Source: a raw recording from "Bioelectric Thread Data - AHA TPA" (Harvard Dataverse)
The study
The authors make fibrin threads seeded with human iPSC-derived cardiomyocytes (WTC-GCaMP6f) and 5% cardiac fibroblasts, meant to carry excitation between pieces of heart tissue. The collection records electrical and calcium properties of threads under different fabrication and culture conditions.

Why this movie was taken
It is one of repeated, non-independent trials on one thread, unpaced or paced at different rates; this one is paced at 1.2 Hz. Culture was RPMI/B27 (inferred from file names). Four panels show one field. Top: voltage-dye camera (di-4-ANEPPS), raw grey left, -dF/F (0-2%) right; motion and vibration make it an unreliable voltage readout. Bottom: GCaMP6f, raw left, dF/F (0-17.4%) right, brighter meaning higher calcium. Channel identities are inferred. Change runs black-purple-orange-pale yellow against a running baseline (2 s top, 4 s bottom), lightly smoothed and damped in dim areas. Scale 60 µm per original pixel, enlarged 2x. 409 frames of 20 ms (averaged from 1 ms), 0-8.18 s, the whole recording. Ten pulses: first at 0.28 s, then every 0.833 s; site logged "top right". A stimulus does not imply a response. Motion is uncorrected, contraction-blocker use is unrecorded, and glow beside tissue may be scattered light.

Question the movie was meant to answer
When and where does calcium change along the thread, and how does this relate in time to the stimuli?

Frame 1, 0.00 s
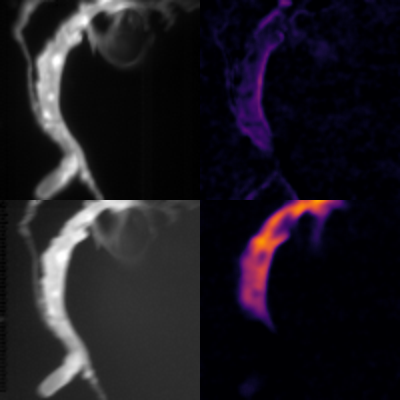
The thread is a strand of fibrin carrying human iPSC-derived cardiomyocytes with a few cardiac fibroblasts. In coupled cardiomyocytes, an action potential passes from cell to cell through gap junctions. In each cell it opens L-type calcium channels, the entering calcium triggers further release from the sarcoplasmic reticulum, and the cell contracts. SERCA and sodium-calcium exchange then clear the calcium, so each beat should appear as a fast GCaMP6f rise and a slower fall. Pacing at 1.2 Hz asks whether each stimulus captures the tissue and how far the response travels.

The thread is already mid-transient, although the first logged pulse is 0.28 s away. GCaMP6f reports raised calcium from the upper end through the thick curved body, strongest in the upper part and weaker lower down, so this beat cannot come from that pulse. It could be spontaneous or follow an unlogged earlier stimulus, and one frame cannot tell whether calcium is rising or falling. The narrow lower tail shows no clear signal and may hold few cardiomyocytes. The side stub shows only a trace, which could be the end of an earlier beat in tissue the present one has not reached. The voltage-dye change is weak: a line along the inner edge, as movement would produce, and a fainter diffuse change that fills the body slightly beyond the calcium, as depolarization could.

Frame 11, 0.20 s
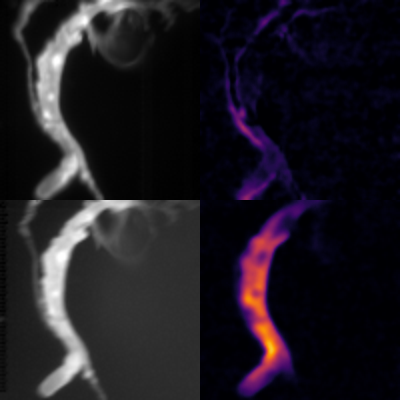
The thread is conducting a calcium wave from its upper end into the side stub, consistent with an action potential passing from cell to cell and triggering release in each region in turn. GCaMP6f brightens first in the lower body, then at the branch point, and by 0.20 s the stub is rising. The front moves at about 1 cm/s at the stated 60 µm per original pixel, or about 2 cm/s if the logged 12 mm field spans the view. Either is slow: 10-20 cm/s is usual for iPSC-derived cardiomyocytes (PMC8209171), so coupling or excitability here is probably poor. The upper end dims over the same period, probably as SERCA and sodium-calcium exchange clear calcium there, so it was already recovering while the lower thread was still rising.

The stub is therefore excitable and connected, while the narrow tail still shows little beyond the branch. The wave precedes the first logged pulse. In two unpaced recordings of this thread, the only beat in 8 s starts in the lower body and spreads both ways, so a wave entering from the upper end more probably follows an earlier, unlogged stimulus.

A faint, diffuse voltage-dye change also crosses the branch and stub, about 20-40 ms before calcium at each place, as depolarization would; the stronger lines along edges still suggest motion.

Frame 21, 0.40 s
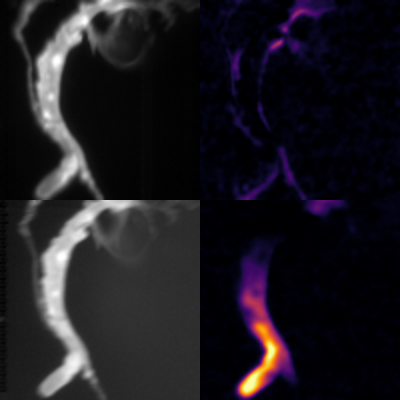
The thread is finishing one calcium wave while a new one begins at the opposite end. GCaMP6f is now strongest in the side stub, which has climbed to match or exceed the branch point, so the old wave has run its full visible course. Behind it the upper body dims in the order it was activated, as expected if SERCA and sodium-calcium exchange clear each region in turn.

The tissue at the upper edge falls to baseline by about 0.30 s, then brightens from 0.36-0.38 s, roughly 0.1 s after the 0.28 s pulse and toward the logged stimulus site. This suggests capture, with the delay probably including conduction from outside the field, but one pairing cannot exclude coincidence. The new rise has not yet entered the curved body. Whether that partly recovered tissue will conduct it is the next test.

The voltage-dye change at the upper end also steps up at about 0.36-0.40 s, within a frame or two of calcium, so here it does not clearly come first. Elsewhere it follows edges and switches from the body's outer to inner side, so motion remains likely there.

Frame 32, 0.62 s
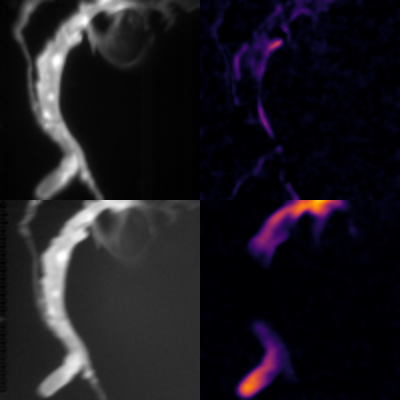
The thread is carrying a second calcium wave into its recovering upper body, partly answering the test set at 0.40 s: this tissue can be excited again. GCaMP6f strengthens at the upper edge, and the front travels along the thread to the upper part of the curve by 0.62 s. It moves at roughly 1 cm/s (at 60 µm per original pixel), like the first wave, so residual refractoriness is not obviously slowing it. The response is still weaker at the front than behind it, which may simply mean that release there is just beginning.

Ahead of the front, the middle body returns to baseline, and recovery progresses through the branch toward the stub, which activated last and is now dimming too. Conduction is slow enough, relative to calcium clearance, for two beats to occupy one thread at once.

Inside the upper body, away from its edges, a faint voltage-dye step now travels with the calcium front and leads it by about 20-60 ms. Contraction follows the calcium rise, so depolarization is the likelier source of this part, although pulling by tissue already active upstream is possible. The strongest dye signal remains along edges, as movement would produce.

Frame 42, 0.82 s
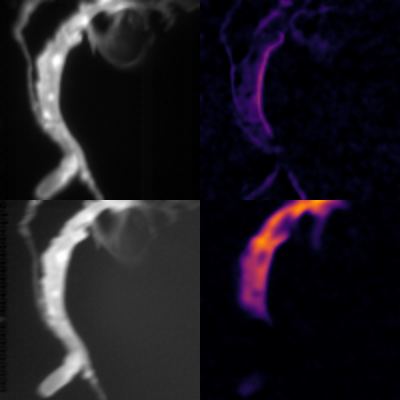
The second wave keeps moving into recovered tissue. The GCaMP6f front travels down most of the curved body at about 1 cm/s (at 60 µm per original pixel), leaving only the lower body, branch and stub unactivated. The stub relaxes almost to baseline by 0.82 s, roughly 0.4 s after its peak, so the overlap of two beats is ending before the second wave reaches it. No logged pulse falls in this interval; this is continued conduction.

Calcium behind the front keeps climbing for about 0.2 s at each place, while the upper edge plateaus and begins to dim. This slow rise may reflect immature calcium handling, though a high-affinity GCaMP can itself stretch a transient (PMC5138832). Two weak patches inside the active body match brightly fluorescent spots in the raw image; a large constant fluorescence, perhaps from debris or dead cells, would dilute dF/F there, so they need not be conduction gaps.

A faint, diffuse voltage-dye change now reaches the lower body about 20-40 ms ahead of calcium, as depolarization would, while the dominant inner-edge line and the edge signals on stub and tail favour tissue movement.

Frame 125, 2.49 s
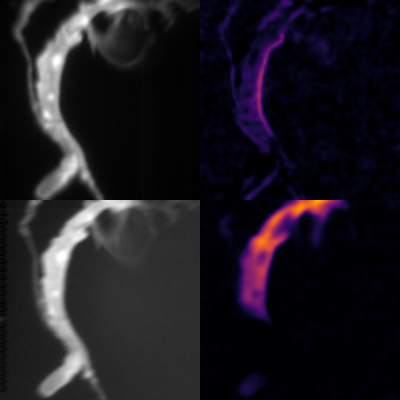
The thread has settled into a steady 1:1 rhythm with the stimuli. At 0.82, 1.66 and 2.49 s, each about 0.54 s after a pulse, the GCaMP6f front sits in almost the same part of the body at similar strength, with no visible dropped beat, slowing or alternation. The latest full wave crosses the branch into the stub, which peaks at about 2.12 s, while the next beat, after the 1.95 s pulse, already enters from the upper end. The beat at 0.00 s fits this phase, so pacing was probably already running. A spontaneous rhythm is unlikely: unpaced, this thread beat only once in 8 s, from the lower body.

The thin outer strand now shows an event of its own. Calcium rises at its bright knot from about 1.96 s, peaks near 2.25 s at about 2.5%, and by 2.38 s is spreading up the strand. Its rise and fall resemble those of a beat, yet it accompanied none of the three earlier waves, so these are probably cardiomyocytes firing spontaneously and not coupled to the main thread.

The branch and stub show the largest dF/F mainly because their resting fluorescence is lower; their absolute change is similar to the body's. The voltage-dye edge lines differ between matched beats, which favours motion.

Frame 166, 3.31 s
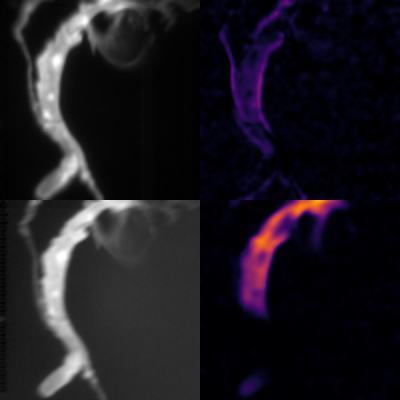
The thread repeats the same paced cycle, with no visible dropped beat or alternation. The wave belonging to the 1.95 s pulse crosses the branch, enters the stub at about 2.66-2.75 s, and peaks there at about 2.94 s, one pacing interval after its previous peak. The next calcium rise appears at the upper edge by 2.89 s, about 0.11 s after the 2.78 s pulse, and again fills most of the curved body by 3.31 s. Because travel and slow calcium release together outlast one interval, the stub peaks after the next pulse, which did not trigger it.

The outer strand's own wave keeps moving upward. Its knot is quiet by about 2.8 s, while calcium at the strand's upper visible end reaches half-height at 2.74 s, peaks near 2.95 s and is fading by 3.31 s. This takes about 0.7 s over a short distance, some eight times slower than the main thread's wave, and no paced beat disturbs it, so the strand is probably a sparse, separately beating group of cells.

The voltage-dye edge lines are arranged differently than at 2.49 s although calcium barely differs, so motion probably shapes them. The faint diffuse change within the body again leads calcium by 20-60 ms, as depolarization would and contraction, which follows calcium, should not.

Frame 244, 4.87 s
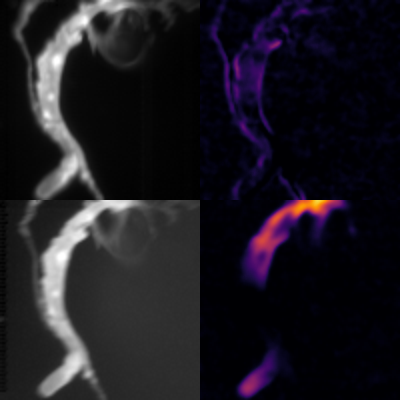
The thread keeps answering every pulse. Calcium stops higher in the curved body at 4.87 s than at 3.31 s only because this moment comes earlier in the beat, about 0.42 s after the 4.45 s pulse rather than 0.53 s. At matched delays, 3.31 and 4.15 s agree in front position and strength, as do 4.05 and 4.87 s, so conduction and release show no visible drift. The upper edge relaxes to baseline by about 4.4 s and brightens again by 4.54 s, while the previous wave is still peaking in the branch and stub. One transient there lasts nearly 0.7 s, so much faster pacing would leave residual calcium; in two recordings of this thread paced at 1.8 Hz, some early beats fail in the upper curve in one and capture is irregular in the other.

Once its wave has faded, the outer strand stays quiet through these beats, so the main thread does not drive it.

The voltage-dye signal separates into two parts. A faint diffuse change reaches the stub at about 4.32 s, just before its calcium rise, and is probably depolarization. The lines on the outer strand and tail repeat about 2.8 times a second, as they also do in the 1.8 Hz recordings, so they are most likely vibration rather than pulling by the beating thread.

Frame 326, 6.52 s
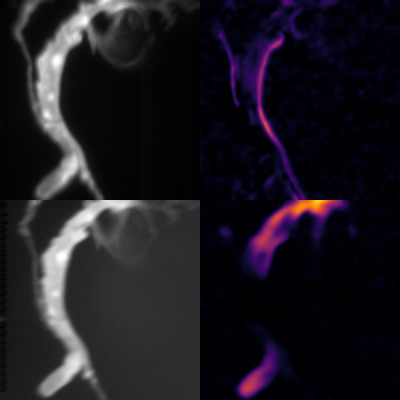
The thread still captures every pulse, and two more cycles bring no visible fatigue or alternation. At 5.69 and 6.52 s, both about 0.41 s after a pulse, calcium front position and strength agree closely; the slightly more advanced front at 4.87 s fits its roughly 15 ms later phase. The 5.28 s beat travels down the body at about 1 cm/s (at 60 µm per original pixel) and is half-risen in the stub by 6.09 s, without a resolvable pause at the branch. A side branch can drain depolarizing current and delay conduction, but the tail shows little activation and may be too thin or poor in cardiomyocytes to do so. The stub peaks around 6.28 s, as the 6.11 s pulse's wave enters from above.

The outer strand fires again on its own. GCaMP6f rises at the same knot from about 6.24 s and is near its peak, about 2.5%, at 6.52 s, 4.3 s after the previous event, while five paced waves have passed in the thread beside it. The same site, size and time course make a second spontaneous calcium transient much likelier than movement.

The voltage-dye inner-edge line is stronger than at 4.87 s despite similar calcium, again favouring motion.

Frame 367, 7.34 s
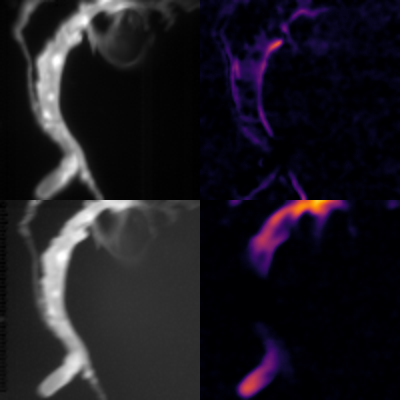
The thread completes another captured beat and returns to nearly the same state, showing no visible fatigue or alternation. At 7.34 s, 0.39 s after the 6.95 s pulse, GCaMP6f again shows calcium in the upper body and stub with the middle body at baseline; the front is marginally less advanced than at 6.52 s, as the roughly 15 ms earlier phase predicts. The 6.11 s beat crosses the branch between 6.80 and 6.94 s, and the stub stays bright through 7.20 s while the next wave enters above.

The middle body activates by 6.66 s and recovers by 7.34 s, so clearance finishes within one pacing interval. Raw resting GCaMP6f has drifted down by one to two percent since the start, as bleaching would do, so no rise in resting calcium is apparent.

The outer strand's second wave climbs as the first did: the knot fades by about 7.0 s, the middle of the strand reaches half-height at 6.72 s and its upper visible end at 7.16 s, peaking near 7.35 s. It again ignores the paced beats.

The voltage-dye inner-edge line is weaker than at 6.52 s despite matching calcium, favouring variable movement. The diffuse signal that crosses the branch and stub by about 6.82 s, just ahead of stub calcium, is probably depolarization.

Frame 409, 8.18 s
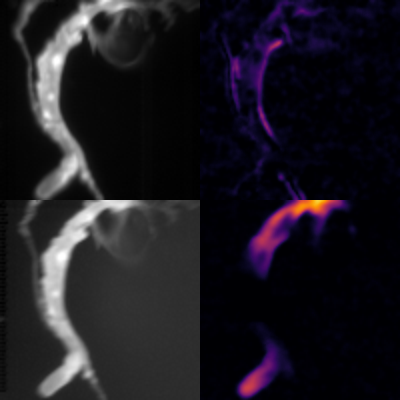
The thread completes one more captured beat and is carrying the last when recording ends, at almost the same phase and GCaMP6f pattern as 7.34 s. The wave from the 6.95 s pulse reaches the lower body by 7.62 s and the stub by 7.76 s. The stub is brightest around 7.96 s, about 1 s after that pulse. The upper edge clears by 7.76 s, then rises again by 7.88 s, about 0.1 s after the final 7.78 s pulse, whose wave is not recorded reaching the stub.

Every logged pulse is thus followed by a wave from the same end, with no visible slowing or alternation. The thread's timing holds to within a few milliseconds, and in unpaced recordings the same thread beat only once in 8 s, from elsewhere, so 1:1 capture is the only reasonable reading. The outer strand's second wave, by contrast, fades from its upper end by about 7.8 s, out of step with the pulses.

The voltage-dye line moves from the inner to the outer edge by about 7.64-7.72 s and back by 7.90 s, a swing of roughly 0.35 s that matches the vibration seen in strand and tail rather than the 0.83 s beat; calcium remains the most reliable evidence of conduction.

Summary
The thread behaves as an excitable cable that here conducts one way. Probably an action potential passes between coupled cardiomyocytes and each region releases calcium in turn, then clears it, most likely through SERCA and sodium-calcium exchange. At 0.00 s a calcium wave is already travelling from the upper end, before the first logged pulse, and it peaks in the side stub around 0.45 s. The next wave appears at the upper edge from 0.36-0.38 s, about 0.1 s after the 0.28 s pulse. It is in the upper curve at 0.62 s, while the stub still recovers. The cycle then repeats with every pulse to 8.18 s: calcium rises at the upper edge about 0.1 s after the pulse, fills most of the curved body by about 0.5 s, enters the stub after 0.7-0.8 s and peaks there around 1 s. The front moves at about 1 cm/s at 60 µm per original pixel (about 2 cm/s if the logged 12 mm field spans the view), and each region returns to the running baseline between beats. There is no visible fatigue, alternation or dropped beat. The thin outer strand follows a rhythm of its own, with calcium waves starting at its knot at about 2.0 and 6.3 s. The voltage-dye edge lines are mostly movement, including a shake of about 2.8 cycles per second; a faint step inside the thread, 20-60 ms ahead of calcium in nearly every beat, is probably depolarization.

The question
The movie clearly answers when and where calcium changes. It rises from the upper end, toward the logged stimulus site, through the body and branch into the stub; the tail shows little. The kymograph shows ten evenly spaced, similarly sloped waves through the lower thread. The first precedes the logged pulses, and the last pulse's wave is still in the upper body at the end. Every pulse is followed by a wave at the same delay, within about 10 ms. A spontaneous rhythm near 1.2 Hz is very unlikely: two unpaced recordings of this thread each show a single beat in 8 s, starting in the lower body and spreading both ways, and in one recording at 1.8 Hz the thread follows the faster pulses after early failures. Pacing probably began before the first logged pulse.

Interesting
First, conduction is slow enough that two beats share one thread (0.62, 6.52 s). It is at least five times slower than the 10-20 cm/s given for iPSC-derived cardiomyocytes (PMC8209171). Sparse gap junctions, low sodium current or gaps between cells could explain it, and would make a thread a delaying bridge between tissues. The overlap is certain, the cause a guess. Test with connexin-43 staining, sodium-current measurement and stepped pacing rates, with motion blocked.

Second, the outer strand beats alone. Calcium starts at its knot and takes 0.7-0.9 s to climb a short way, some eight times slower than the main wave, and repeats after 4.3 s; both 1.8 Hz recordings show the same pattern at intervals of 5-5.5 s. The events are clear; that these are spontaneously active cardiomyocytes uncoupled from the thread is an inference. Test by pacing the strand directly, staining for troponin and connexin-43 where it meets the thread, and recording longer.

Third, the wave turns into the stub without a resolvable pause, while the adjoining tail stays nearly silent. The tail may contain mostly fibrin or fibroblasts, so it draws little current; confidence is moderate because a thin strand gives little signal. Test by troponin and vimentin staining, stimulating the tail directly, and cutting it while measuring branch delay. The larger dF/F in branch and stub needs no special cells: their resting fluorescence is lower, and their absolute change is like that of the body.

